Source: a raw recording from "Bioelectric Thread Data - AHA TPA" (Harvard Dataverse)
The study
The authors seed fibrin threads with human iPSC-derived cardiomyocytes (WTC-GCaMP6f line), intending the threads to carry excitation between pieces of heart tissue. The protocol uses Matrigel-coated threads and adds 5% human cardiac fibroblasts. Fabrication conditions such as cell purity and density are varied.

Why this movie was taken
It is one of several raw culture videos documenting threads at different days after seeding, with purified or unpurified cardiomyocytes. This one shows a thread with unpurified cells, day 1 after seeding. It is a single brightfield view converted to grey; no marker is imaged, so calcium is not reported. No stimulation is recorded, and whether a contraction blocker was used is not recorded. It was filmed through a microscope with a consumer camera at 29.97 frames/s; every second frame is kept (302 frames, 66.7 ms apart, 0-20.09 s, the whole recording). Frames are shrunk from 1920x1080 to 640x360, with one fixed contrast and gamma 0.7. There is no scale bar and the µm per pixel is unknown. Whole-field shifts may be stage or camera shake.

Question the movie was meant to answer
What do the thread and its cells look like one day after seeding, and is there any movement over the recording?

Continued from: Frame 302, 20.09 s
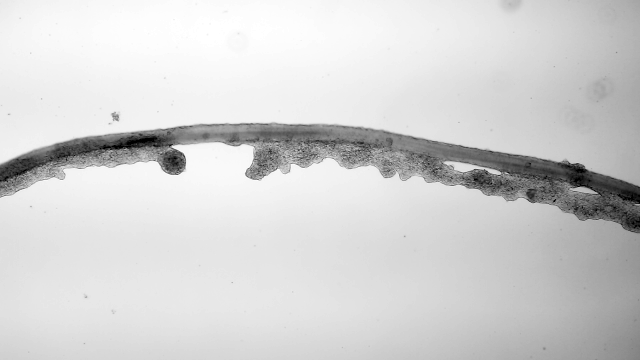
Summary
One day after seeding, cells form a cohesive band along one flank of the fibrin thread, interrupted by a nearly bare stretch. From 0 to about 2.7 s the tissue rests. It then twitches five times, peaking near 3.0, 7.1, 11.1, 15.2 and 19.2 s, a mean interval of 4.06 s or about 15 beats per minute. In each twitch, thread and band bow toward the bare flank by about a quarter of the thread's width over roughly 0.3 s, and the tissue also slides slightly along the thread; it recoils within about 0.5 s, while loose particles stay put. The tissue rests between beats and ends at rest at 20.09 s.

The likely mechanism is spontaneous depolarisation of pacemaking cardiomyocytes, followed by calcium release and crossbridge cycling. Cell junctions and integrins would pass the force to the fibrin. Because the band lies on the concave side, its shortening bends the thread; as calcium falls, the elastic fibrin springs back. The return to the same resting shape shows no visible lasting set or detachment. Calcium, voltage and force were not measured.

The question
The movie answers the question clearly for appearance and movement, and only partly for cause. The frame at 0.00 s shows a continuous thread with uneven, one-sided coverage, a rounded clump and a blunt lobe flanking the bare stretch, and openings beneath the band. The tissue does move: 15.15 s, near the fourth peak, shows the middle and far thread raised compared with rest at 0.00, 5.87 and 20.09 s, and 2.74 s and 10.88 s show the slight starts of the first and third twitches. Five repeats with still particles argue against stage shake. Spontaneous beating is the best explanation, but unrecorded pacing, a driver outside the field and excitation across the bare stretch remain untested.

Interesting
1. The rhythm is slow, yet steady, with intervals of 4.0 to 4.1 s and no visible extra beats in this unpurified tissue. One dominant pacing source could entrain the rest. Non-myocytes may slow it, but purity alone is not enough to explain the rate: in sister recordings an unpurified day-3 thread twitches about every 3 s, a purified day-5 thread about every 7.5 s and a dense purified day-7 thread about every 1 s. The rhythm is certain over five beats; its cause is not. GCaMP6f imaging at controlled temperature, comparing purified and unpurified threads of the same age and density, would test this.

2. The longer opening rides along with little change in shape, so one-sided tissue seems to spend much of its shortening on bending. The small opening by the far clump widens by about a sixth at each peak, because the thread rises more than the band, as expected if the band acts like a bowstring. Uneven coverage could therefore set how the thread moves. I am moderately confident. Tracking local strain on one-sided and evenly coated threads, with and without a myosin inhibitor, would test it.

3. The order of movement changes between beats although the amplitude does not. In the first beat the bow leads the slide along the thread by about 0.04 s, in the fifth they start almost together, and in the second to fourth the slide leads by roughly 0.04 to 0.1 s. At 10.88 s the slide is shared by near and far parts, so it does not mark a start at the rounded clump. Two contracting regions, one perhaps outside the field, could follow the same rhythm with variable delay. Confidence is low, as the lags are close to one frame. Fast calcium or voltage mapping over the whole thread, repeated after cutting the band or thread at the bare stretch, would separate electrical from mechanical coupling.

